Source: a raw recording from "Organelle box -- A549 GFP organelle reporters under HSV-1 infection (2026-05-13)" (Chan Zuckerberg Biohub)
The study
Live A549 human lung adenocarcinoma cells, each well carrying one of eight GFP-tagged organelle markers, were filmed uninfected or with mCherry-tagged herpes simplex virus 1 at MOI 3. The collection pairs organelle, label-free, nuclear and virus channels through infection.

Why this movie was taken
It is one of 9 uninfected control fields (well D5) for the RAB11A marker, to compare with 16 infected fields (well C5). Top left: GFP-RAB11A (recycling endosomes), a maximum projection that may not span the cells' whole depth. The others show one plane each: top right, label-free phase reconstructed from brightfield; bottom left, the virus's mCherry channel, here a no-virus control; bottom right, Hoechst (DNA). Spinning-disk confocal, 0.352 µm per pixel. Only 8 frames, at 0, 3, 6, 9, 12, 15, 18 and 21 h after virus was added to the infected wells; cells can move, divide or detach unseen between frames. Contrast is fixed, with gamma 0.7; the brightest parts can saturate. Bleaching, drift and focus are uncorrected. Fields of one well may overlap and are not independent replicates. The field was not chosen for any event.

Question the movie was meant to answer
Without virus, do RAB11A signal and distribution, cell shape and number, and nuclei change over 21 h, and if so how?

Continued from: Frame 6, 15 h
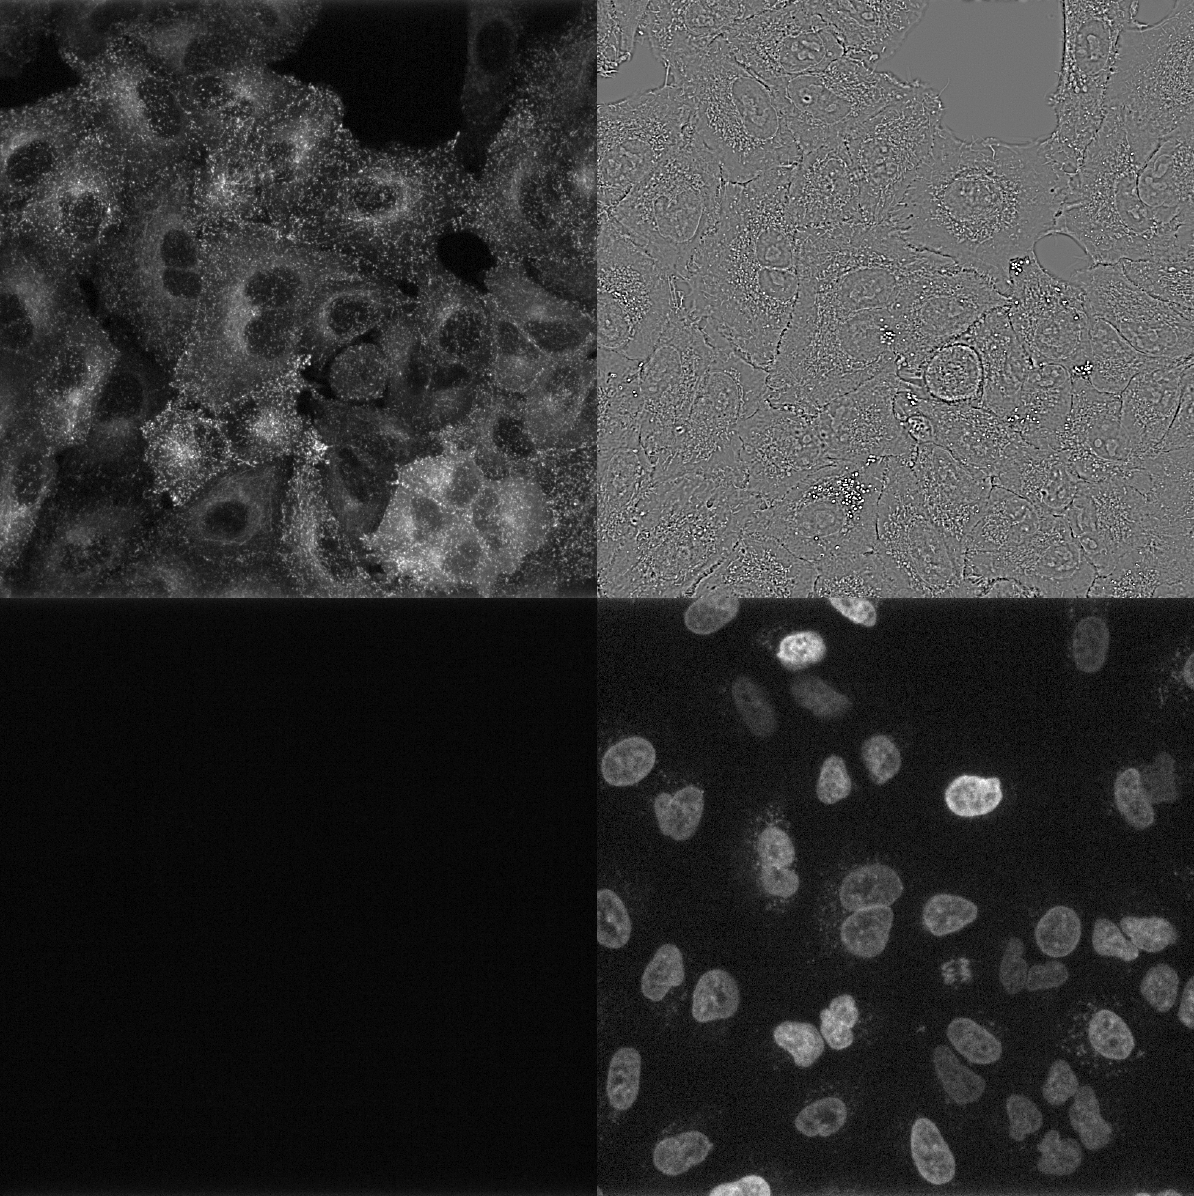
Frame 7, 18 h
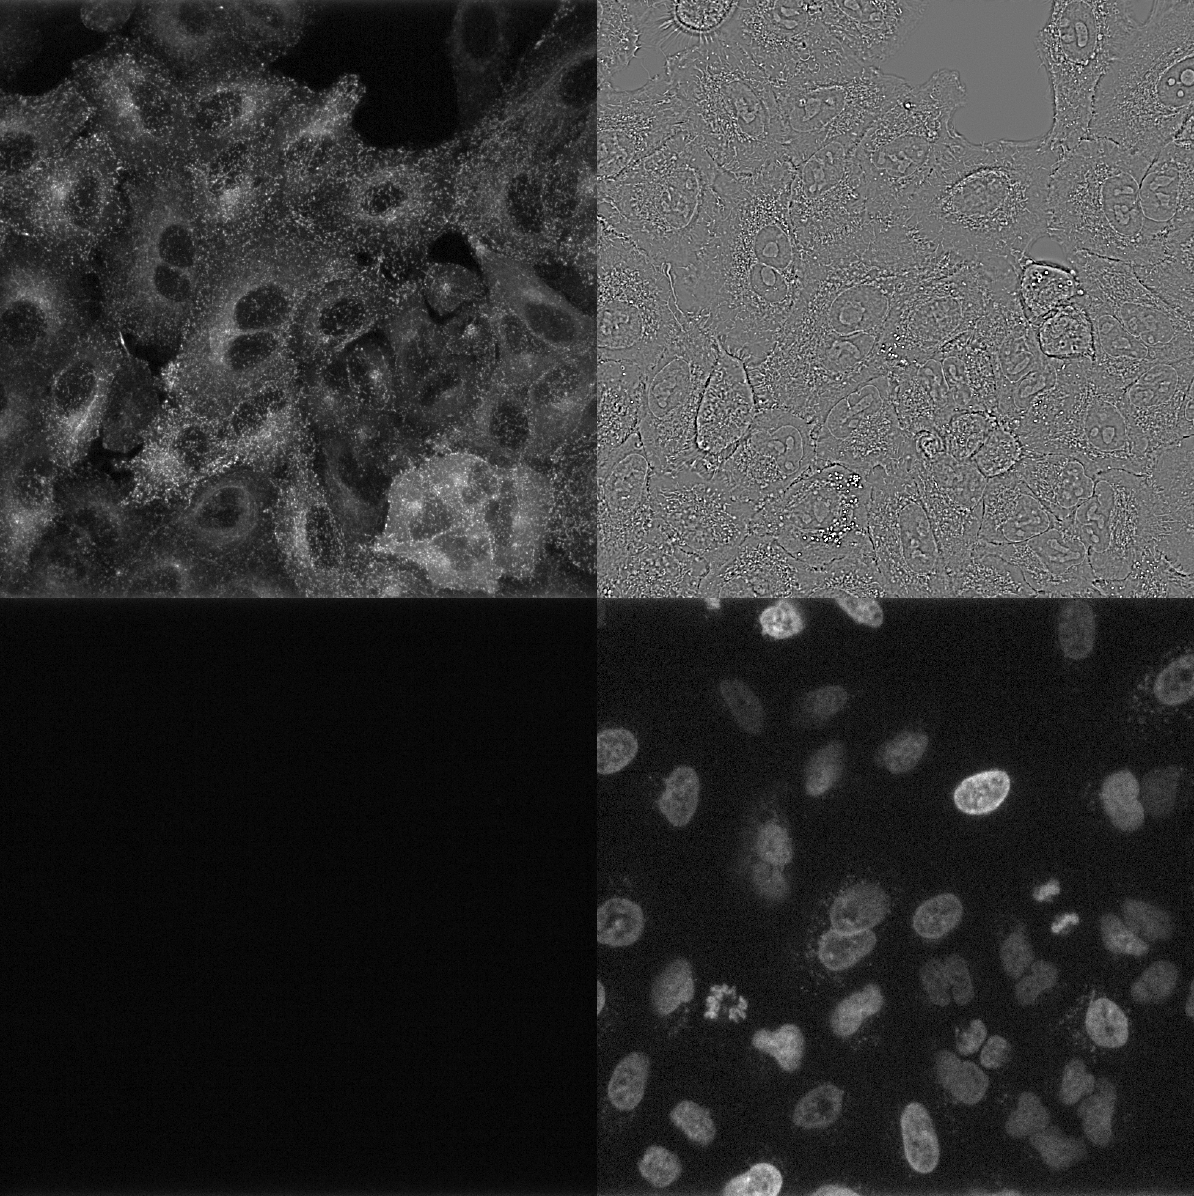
Division is now the main activity in this uninfected sheet, with three cells caught at different mitotic stages. The rounded cell from 15 h has given way to two adjacent, dim nuclei in flattened cells, so its mitosis was completed. Beside the shrinking right-hand gap, a previously interphase cell has separated its DNA into two compact plates about 13 µm apart within two small daughters, in late anaphase or telophase. At left, another cell's DNA forms a ragged ring of chromosomes, probably prometaphase; it is pulling in, which has probably reopened slits beside it. A round cell at the top edge, anchored by radial retraction fibres, also contains condensed DNA.

RAB11A changes with mitotic stage. It is dim, without a dense cluster, in the prometaphase cell and hazy in the round top cell. In each late-anaphase daughter it forms a focus on the pole side of the chromosomes, two to three times brighter than the nearby cytoplasm. In HeLa cells, Rab11 endosomes gather at the centrosomes from anaphase and build up through cytokinesis (PMC8933627), so vesicles here are probably regathering before nuclei re-form.

Below the centre, one nucleus has become two small ones in compact cells, implying an unseen division. The post-mitotic pair's RAB11A foci have loosened as the cells spread. A RAB11A-rich protrusion narrows the top gap. The binucleate cell persists, and mCherry remains absent.

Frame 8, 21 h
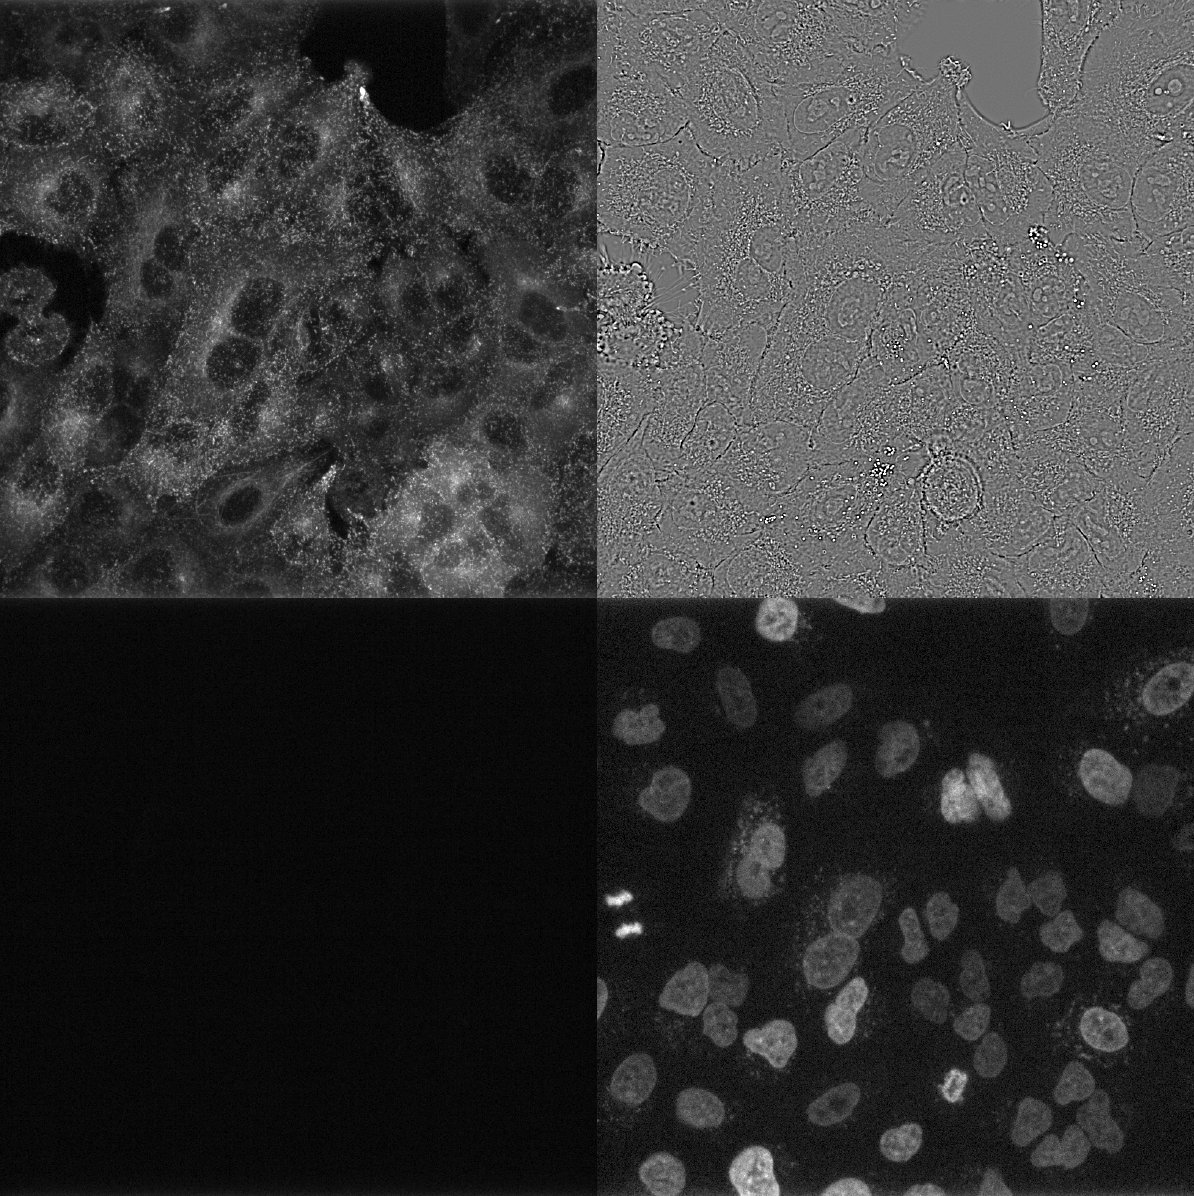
The uninfected cells are still dividing at 21 h, with two mitotic figures in a now crowded sheet. The late-anaphase pair beside the right-hand gap has re-formed decondensed nuclei and spread, closing that gap. The prometaphase ring at left has given way to two small, dim nuclei, and the brightest interphase nucleus to an adjacent pair, implying a division unseen between frames.

At the left edge, another cell has separated its chromosomes into compact parallel plates about 11 µm apart, in late anaphase or telophase, and a cleavage furrow pinches between the daughters, so cytokinesis is in progress. Both daughters concentrate RAB11A puncta just poleward of the chromosomes, as the 18 h pair did, strengthening the idea that vesicles regather at the spindle poles. Their margins are blebbed and pull away from neighbours, opening a space crossed by retraction fibres; cortical contractility probably drives this. Below centre, a rounded cell holds a ring of condensed chromosomes, probably prometaphase or metaphase seen along the spindle axis; its RAB11A is dim, with no such focus.

At the top gap, the protrusion has narrowed to a RAB11A-rich tip with a ruffled knob, suggesting retraction with vesicles crowded inside. The binucleate cell persists. Over 21 h, division and spreading changed this control far more than RAB11A's punctate distribution did, without mCherry signal.

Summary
RAB11A recycling endosomes return internalised receptors and membrane to the cell surface, and in other cells to the division furrow. Here the uninfected A549 cells kept this traffic punctate and often juxtanuclear while they spread and multiplied. From 0 to 6 h, cells extended across open space. One cell's RAB11A-rich tip met its neighbours, and concave edges suggested contractile arcs.

From 9 h, division dominated. Likely prometaphase appeared at the top at 9 h, late anaphase or telophase at the right at 12 h, and further mitoses at 15, 18 and 21 h, while paired small nuclei implied others unseen. RAB11A followed mitotic stage: scattered or hazy, without a juxtanuclear cluster, in early mitotic cells; brighter where the 12 h daughters met; and focused on the pole side of the chromosomes in late-anaphase daughters at 18 and 21 h. The two daughters at 15 h carried juxtanuclear foci that loosened by 18 h. This fits HeLa cells, where Rab11 endosomes gather at centrosomes from anaphase and then beside the bridge (PMC8933627). By 21 h the sheet was nearly continuous, apart from the top gap and spaces beside dividing cells.

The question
The movie answers this partly. Cell number and shape clearly change: nuclei rise from about 30 at 0 h to between 55 and 60 at 21 h, through division plus some immigration, and cells spread from about 60% to 96% of the field. Nuclei mostly change by mitosis (12, 15, 21 h), although some compact, lobed nuclei at 0 h smooth by 6 h. The lack of mitotic figures before 9 h is particular to this field, since neighbouring control fields show them between 0 and 6 h.

RAB11A stays punctate without lasting relocalisation: punctum contrast relative to mean signal barely changes. Signal per covered area falls by about a quarter and the brightest patches by about a third, yet total signal in the field rises by nearly a fifth. Spreading and dilution by division therefore probably explain much of the dimming, but bleaching, new synthesis and focus cannot be separated. Three other fields of this well dim by about 30 to 35% per area, so infected cells should be compared at matched times. Three-hour sampling limits rates. mCherry stays absent.

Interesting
1. Two cells that appear binucleate, one central and one to its left, never visibly divide, whereas the neighbour with unequal nuclear lobes gives two cells by 15 h. Binucleation may have triggered p53-dependent arrest: A549 cells forced to fail cytokinesis stabilise p53 through the PIDDosome (PMC5287111), although other work found no general checkpoint against binucleation (PMC554097). Some single-nucleus cells also did not divide during filming. Non-division is fairly certain; arrest is a guess. Test: longer filming with a FUCCI reporter and p53 or p21 knockdown.

2. Small Hoechst-positive puncta surround some nuclei from the start and are prominent at 21 h. They could be dye in lysosomes, mitochondrial DNA, cytosolic DNA or mycoplasma. Their presence is clear, their identity unknown. They matter because they could be mistaken for an infection effect. Test: costain lysosomes, mitochondria and anti-DNA, and run mycoplasma PCR.

3. The RAB11A-rich patch at lower right gains nuclei while staying bright, suggesting heritable high expression in a clone, although fused or multinucleate cells are possible. Confidence is moderate. Test: membrane labelling and lineage tracking at short intervals, and comparison of growth with GFP level in sorted cells.

